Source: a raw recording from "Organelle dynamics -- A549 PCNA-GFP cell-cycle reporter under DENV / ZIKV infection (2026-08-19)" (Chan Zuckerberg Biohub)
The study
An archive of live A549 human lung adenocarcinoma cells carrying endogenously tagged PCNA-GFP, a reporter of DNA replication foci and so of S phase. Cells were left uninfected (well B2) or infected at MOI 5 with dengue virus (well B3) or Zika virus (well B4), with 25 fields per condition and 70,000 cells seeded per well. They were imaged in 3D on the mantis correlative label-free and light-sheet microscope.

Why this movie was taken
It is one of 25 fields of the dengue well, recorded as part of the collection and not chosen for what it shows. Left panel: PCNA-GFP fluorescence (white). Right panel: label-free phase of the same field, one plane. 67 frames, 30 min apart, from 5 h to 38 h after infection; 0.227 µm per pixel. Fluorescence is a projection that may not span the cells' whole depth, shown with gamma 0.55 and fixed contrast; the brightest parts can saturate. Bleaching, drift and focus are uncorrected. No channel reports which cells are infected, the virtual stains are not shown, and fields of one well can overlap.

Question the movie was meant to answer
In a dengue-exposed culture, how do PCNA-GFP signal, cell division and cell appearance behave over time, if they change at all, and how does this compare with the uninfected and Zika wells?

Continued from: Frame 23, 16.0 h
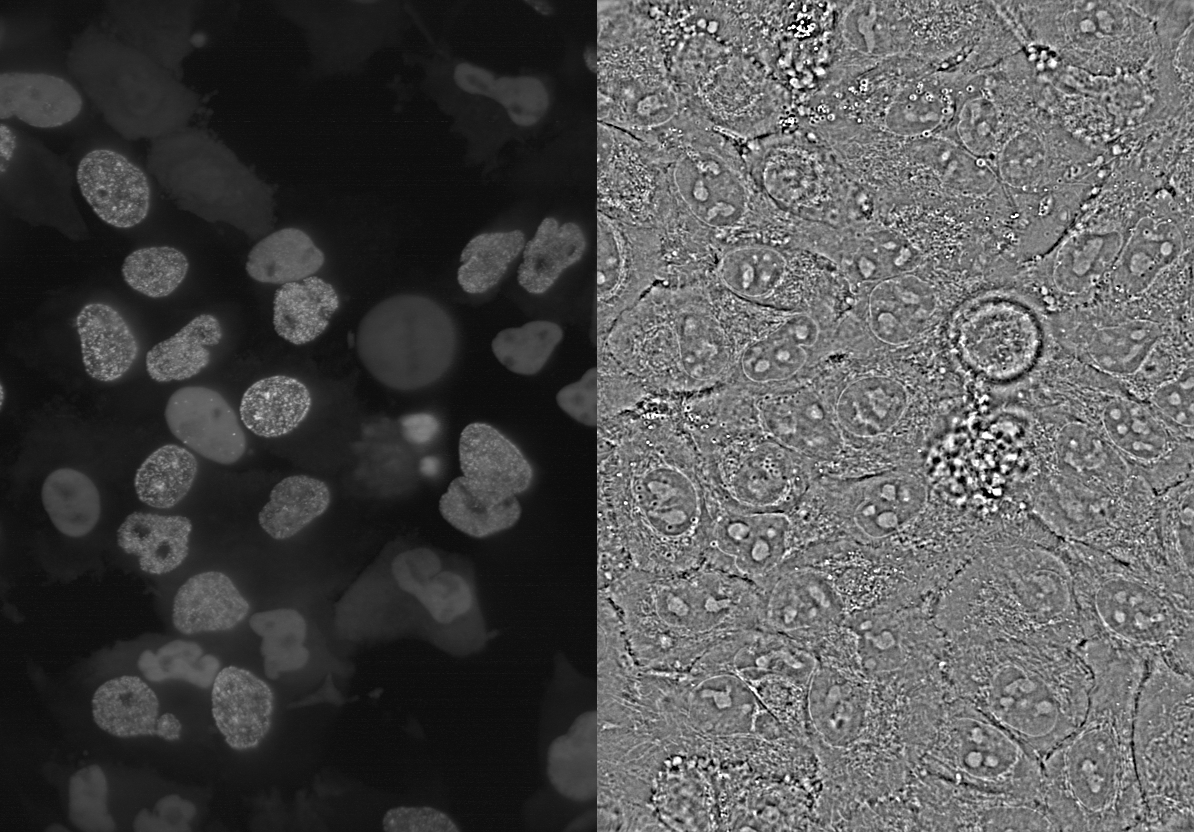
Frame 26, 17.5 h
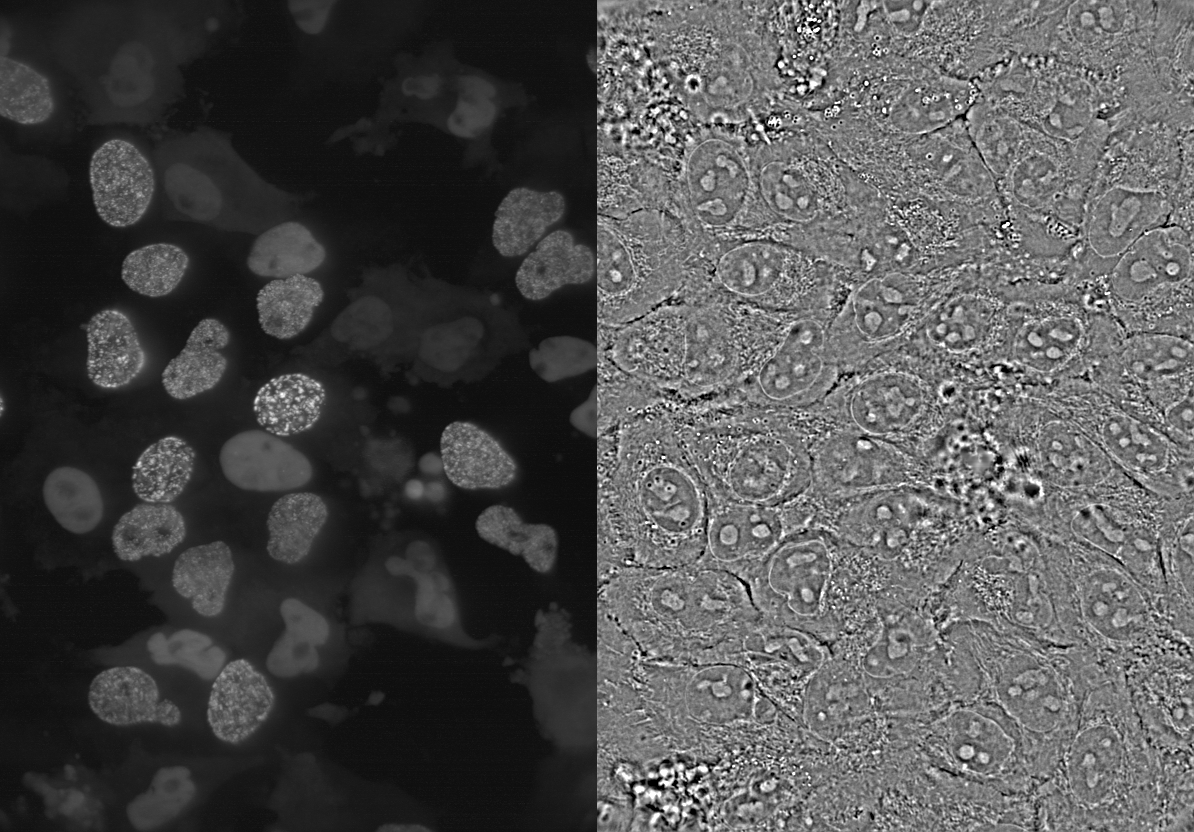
Two sets of daughters rebuild their nuclei while replication advances around them, so mitotic exit still works at 17.5 h. The rounded cell with the dark central band divided by 16.5 h, confirming metaphase. Its blebbing daughters flattened, and by 17.5 h PCNA had gathered in two dim nuclei with nucleolar shadows. The daughters of the formerly round G2 nucleus settle the earlier doubt: PCNA outlines faint nuclei in them from 16.5–17 h. At the lower right edge, a smooth nucleus released its PCNA by 16.5 h as its cell rounded, then the cell blebbed and spread, probably another mitosis.

The rim-lined nucleus now holds large, bright foci, moving into late S, and a nucleus below it coarsens too. Its neighbour lost its last specks by 17.5 h, probably reaching G2.

The apoptotic cell breaks into more small PCNA-positive bodies. At the lower left edge, another nucleus becomes blurred and then mottled in a blebbing cell; death or abnormal division are both possible.

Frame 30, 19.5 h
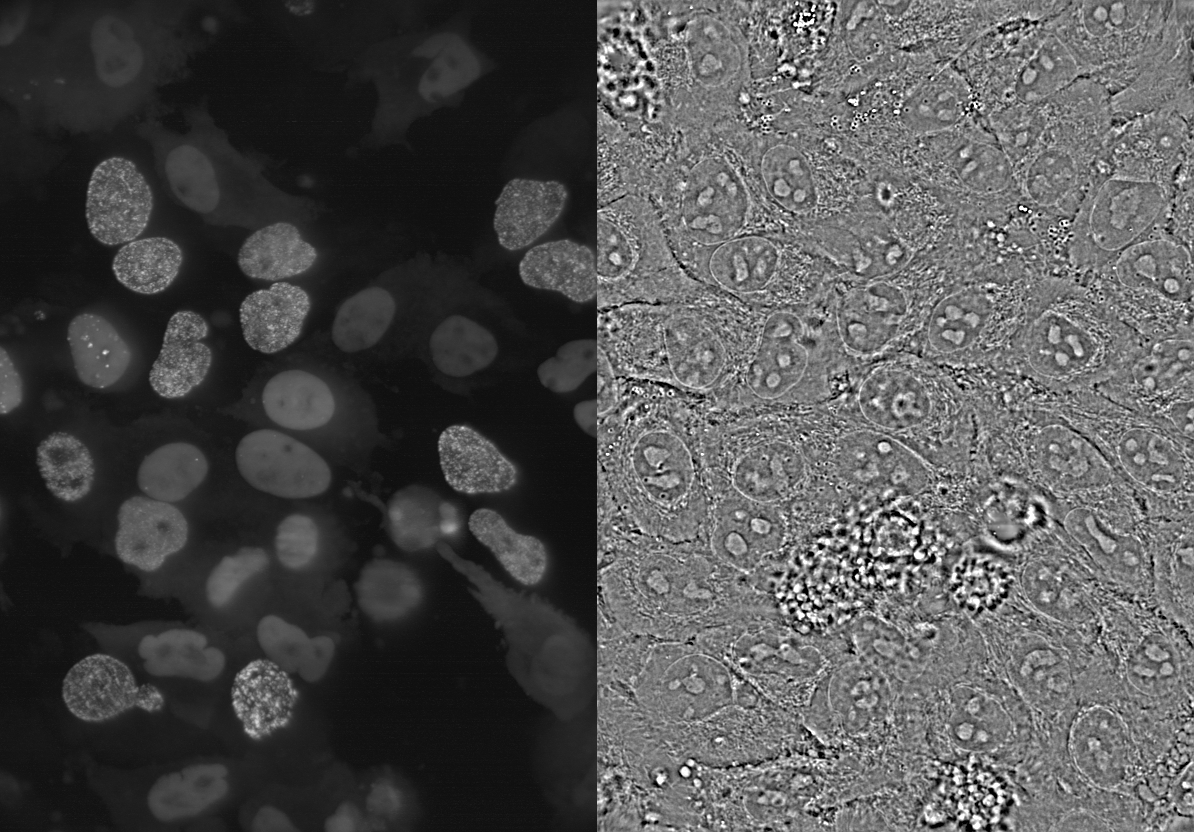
Cell death is now clustering locally while S phase still runs normally in other cells. Beside the earlier apoptotic cell, a spread cell with an irregular nucleus, one of the two daughters of the heart-shaped cell, collapsed into a blebbing mass by 18 h, about 5 h after its birth; the other daughter remains intact. By 19.5 h two more neighbours follow: their nuclei turn compact and blurred and lose PCNA foci as their cytoplasm becomes densely granular in phase. One still held fine foci at 19 h, so it was probably struck during replication; the other had already faded toward smooth. Another blebbing cell appears at the lower edge. Apoptosis is likely, from infection, local signals or stress from imaging; this field cannot separate them.

Elsewhere, three nuclei finish S: coarse foci persist over several frames, then drop to specks within one, by 18.5, 19 and 19.5 h, as the last clamps unload. A smooth nucleus gains foci by 18.5 h, entering S. A nucleus with two prominent nucleoli, focal since 12.5 h, instead fades to a faint mottle at 19 h without coarsening. No new mitosis is evident.

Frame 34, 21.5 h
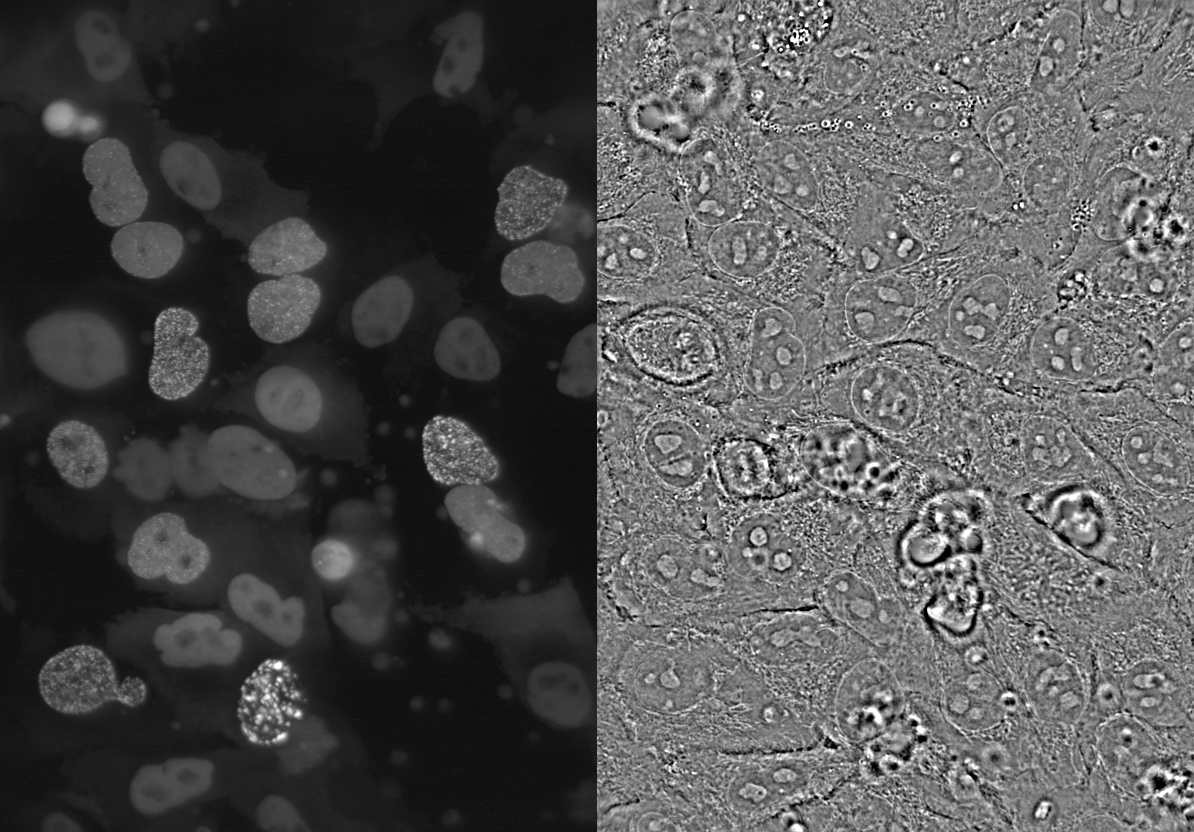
Mitosis resumes beside the dying cells, so neither a general division block nor complete local shutdown has set in. One smooth nucleus released its PCNA as its cell rounded by 21 h, and two lobes, probably daughters, lie there by 21.5 h. The nucleus with a few late-S specks lost them by 20 h, became blurred, and by 21.5 h PCNA filled a rounding cell: envelope breakdown after a short G2.

The two cells beside the first death have broken into blebs and scattered PCNA-positive bodies, supporting apoptosis. A blebbing cell near the top left leaves condensed, bright bodies by 21.5 h, and another blebs at the right edge, so death is no longer confined to one cluster.

Several nuclei, including an adjacent pair, fade from fine foci to a mostly diffuse pool over 1–2 h without a coarse stage. Neighbours stay sharply focal and one reaches bright late-S foci, so focus loss across the field is unlikely. Early S exit, slowed replication or a pattern transition could explain it; infection status remains unknown.

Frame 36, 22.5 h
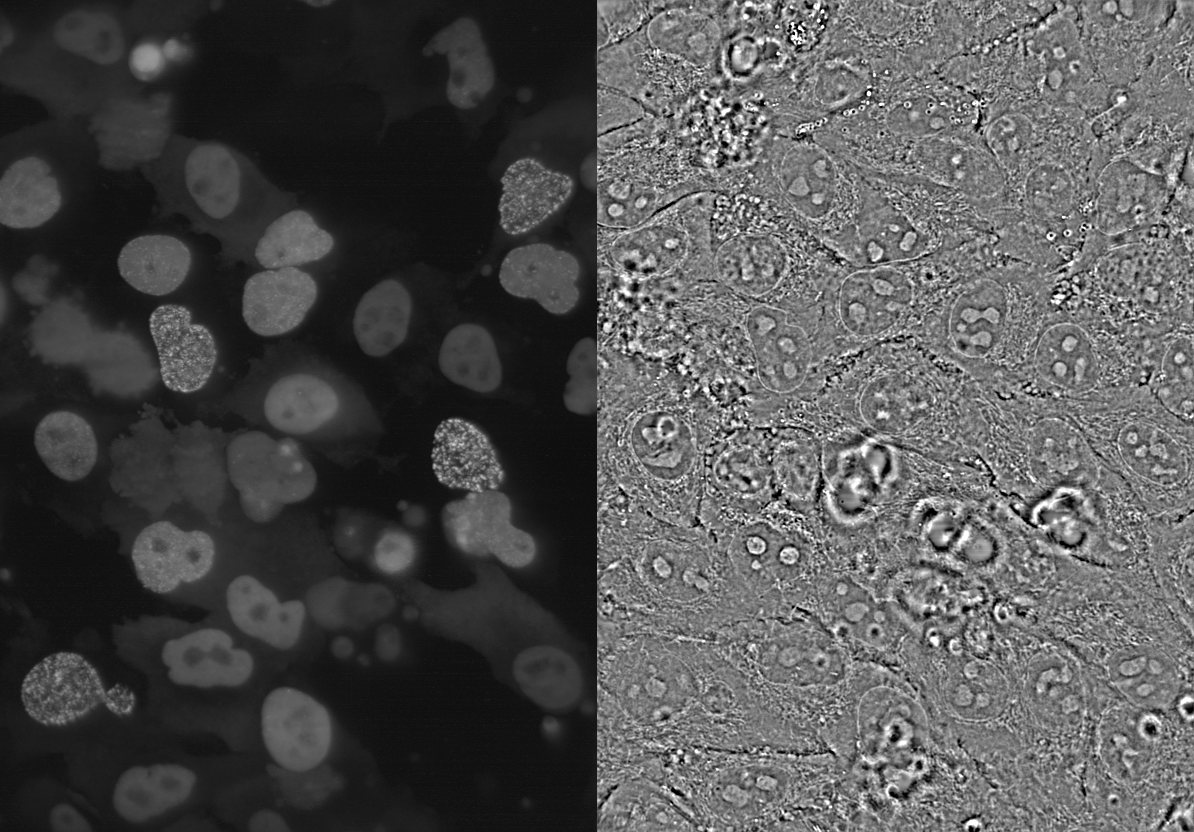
Mitosis and S-phase completion continue alongside deaths, so the population remains mixed rather than arrested. The rounding cell at the left edge split by 22 h, confirming mitotic entry. The earlier two-lobed cell has flattened with ruffled margins, and phase shows two nuclear outlines, supporting daughters. PCNA is still largely diffuse there, so re-import lags behind nuclear re-formation.

The bright late-S nucleus kept only scattered large foci at 22 h and was smooth by 22.5 h, as its last clamps unloaded. The adjacent pair and a nucleus at the left keep fading without visible coarse foci, while neighbours stay sharply focal. The budded nucleus and its attached bud both hold foci, so both contain replicating DNA.

A peanut-shaped, faintly focal nucleus became compact and mottled by 22 h, then its PCNA spread through a densely vesicular cell: probably death, though abnormal mitosis is possible. Two other nuclei became lobed beside bright, refractile bodies, either dying themselves or deformed by apoptotic neighbours.

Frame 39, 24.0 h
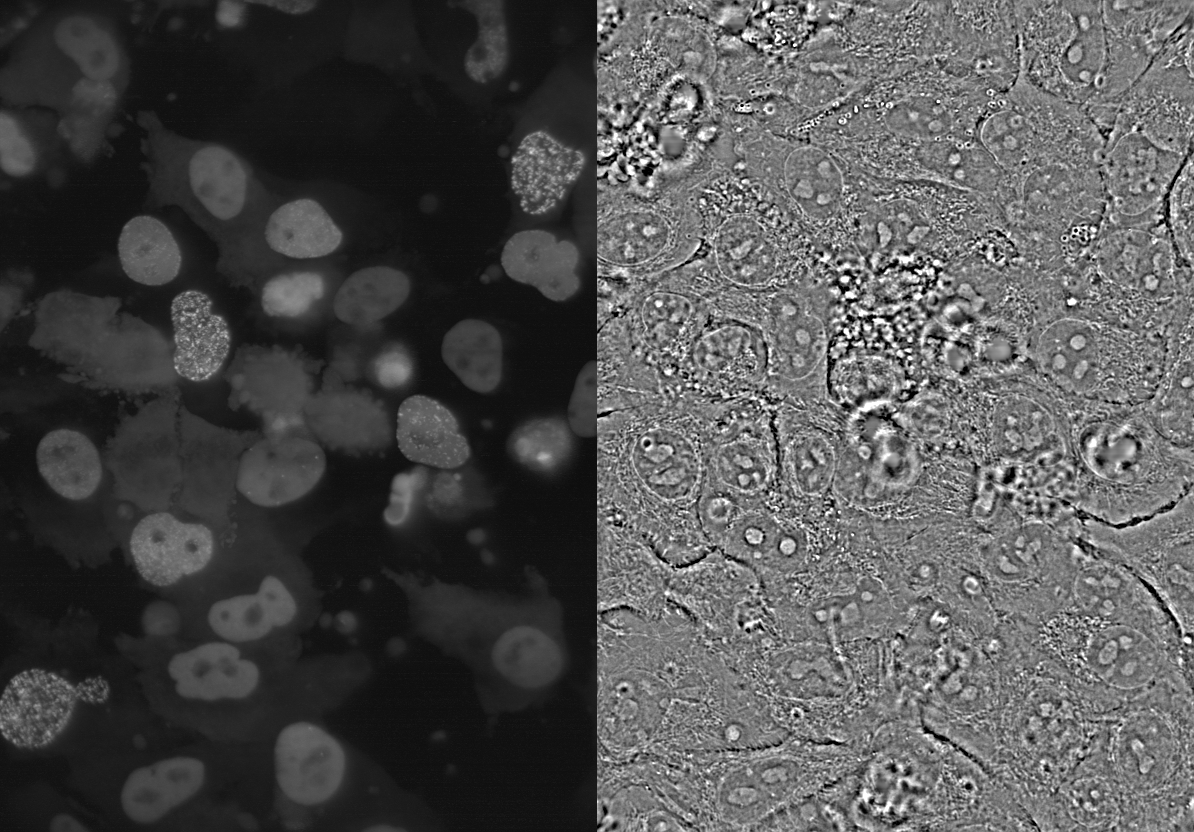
Division, replication and death continue side by side, and this interval resolves two uncertain nuclei. A smooth nucleus released its PCNA as its cell rounded by 23 h, about 4.5 h after finishing S, leaving a faint dark band that is probably the metaphase plate. Two blebbing daughters were present by 23.5 h and are respreading at 24 h, so mitosis itself ran at a normal pace. A cell with almost no PCNA-GFP also shows a metaphase plate in phase at 23.5 h, so the reporter misses some divisions. The two earlier daughter pairs have nuclei in phase, yet PCNA remains largely diffuse 2–2.5 h after division.

Of the two lobed nuclei, one recovered a smooth oval shape, so an apoptotic neighbour had probably deformed it; the other shrank and broke into bright remains, so it was dying.

In the adjacent pair that faded without coarse foci, the lower nucleus has abruptly condensed amid densely vesicular cytoplasm, probably apoptosis. Its upper neighbour is still intact.

A nucleus with dense, moderately coarse foci at 23 h, on the other side of the field, lost most of them by 24 h, and an elongated nucleus near the top edge gained foci, probably entering S.

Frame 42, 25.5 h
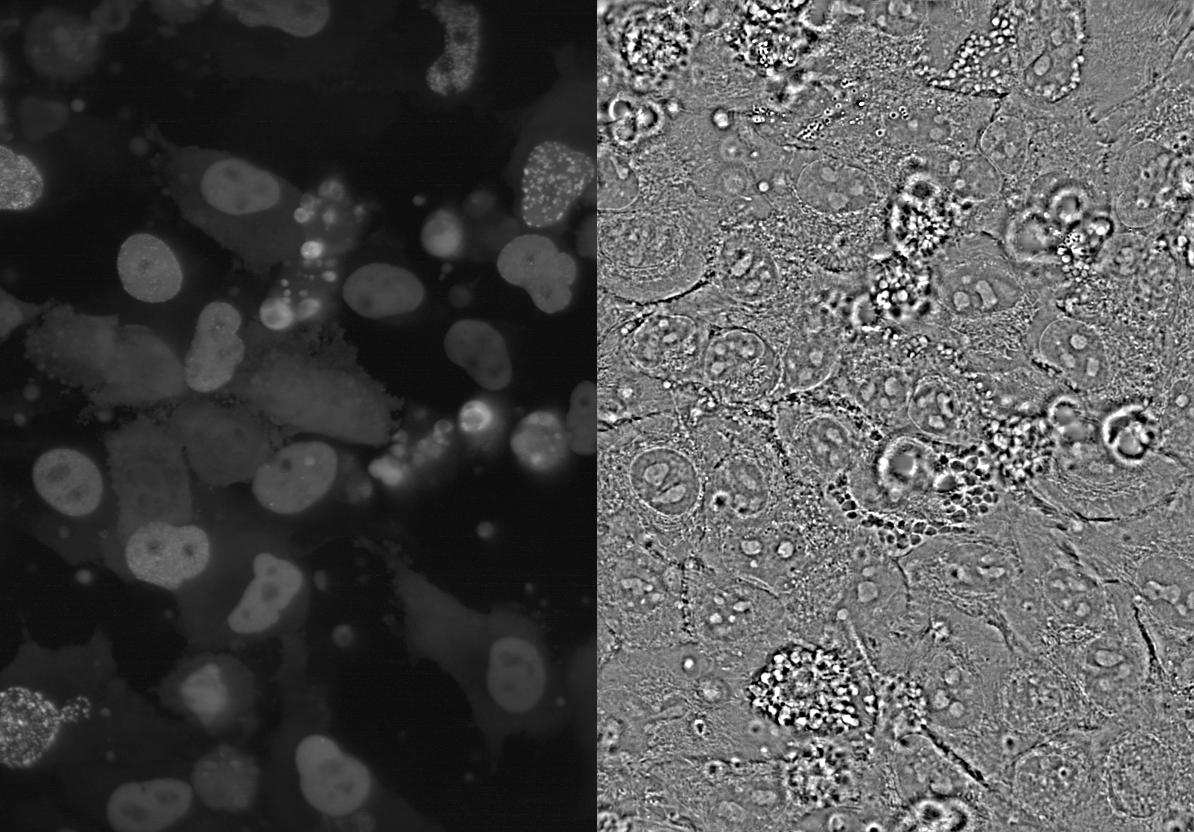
Cell death is now accelerating, and it strikes nuclei whose PCNA foci had faded. The surviving upper neighbour of the faded pair condensed by 24.5 h, as the lower one fragmented, and both were scattered PCNA-positive bodies by 25 h. A third nucleus had dimming foci at 24.5 h, condensed by 25 h and broke up by 25.5 h. Focus loss may therefore sometimes precede apoptosis here. A smooth, foci-free bilobed nucleus also condensed by 25.5 h in densely vesicular cytoplasm, so active replication is not required. Infection is a possible cause but remains unmarked.

A second peanut-shaped nucleus, near the middle of the field, lost dense foci to a few specks by 25.5 h without a clear coarse stage, while the upper-right and budded nuclei coarsen normally toward late S.

The three recent daughter pairs still hold PCNA diffusely 2–4 h after division, though phase shows nuclei; earlier daughters re-imported it within about 1–2 h. Nuclear import or retention is slowed. No new mitosis is evident among cells bright enough in PCNA-GFP to judge.

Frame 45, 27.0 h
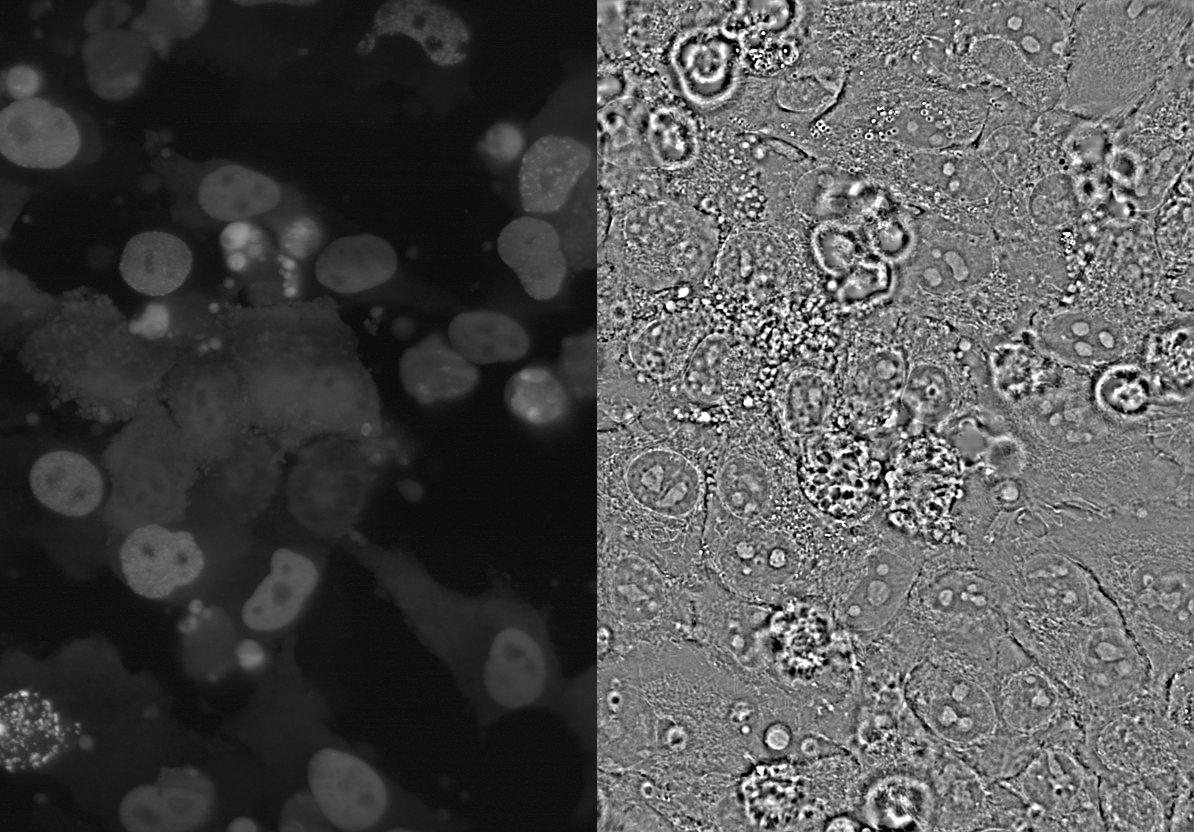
Apoptosis claims the second peanut-shaped nucleus, strengthening the link between focus loss and death. After falling to a few PCNA specks, this nucleus condensed and brightened by 26 h amid densely vesicular cytoplasm, and only small, compact remains are left by 27 h. Blocked replication before death is one possible explanation; a normal S exit is another.

An oval nucleus with a few specks follows a different route. It dropped its late-S foci at 15.5 h and had stayed smooth ever since, about 11 h in apparent G2. Still intact at 26 h within vesicle-laden surroundings, it lost its contained PCNA by 26.5 h without condensing, and by 27 h two dim, granular round bodies lie there. A greatly delayed mitosis with two daughters is likely; a dying cell with a leaking nucleus is not excluded.

A cell with almost no PCNA-GFP rounds up by 26 h and is pinching in two at 26.5 h in phase, so division has not stopped.

Survivors still progress through S phase: the budded nucleus gathers PCNA into large, bright late-S foci, while the upper-right nucleus loses most foci as clamps unload. The recent daughters keep PCNA largely diffuse, so their poor nuclear re-accumulation persists 3.5–5.5 h after division.

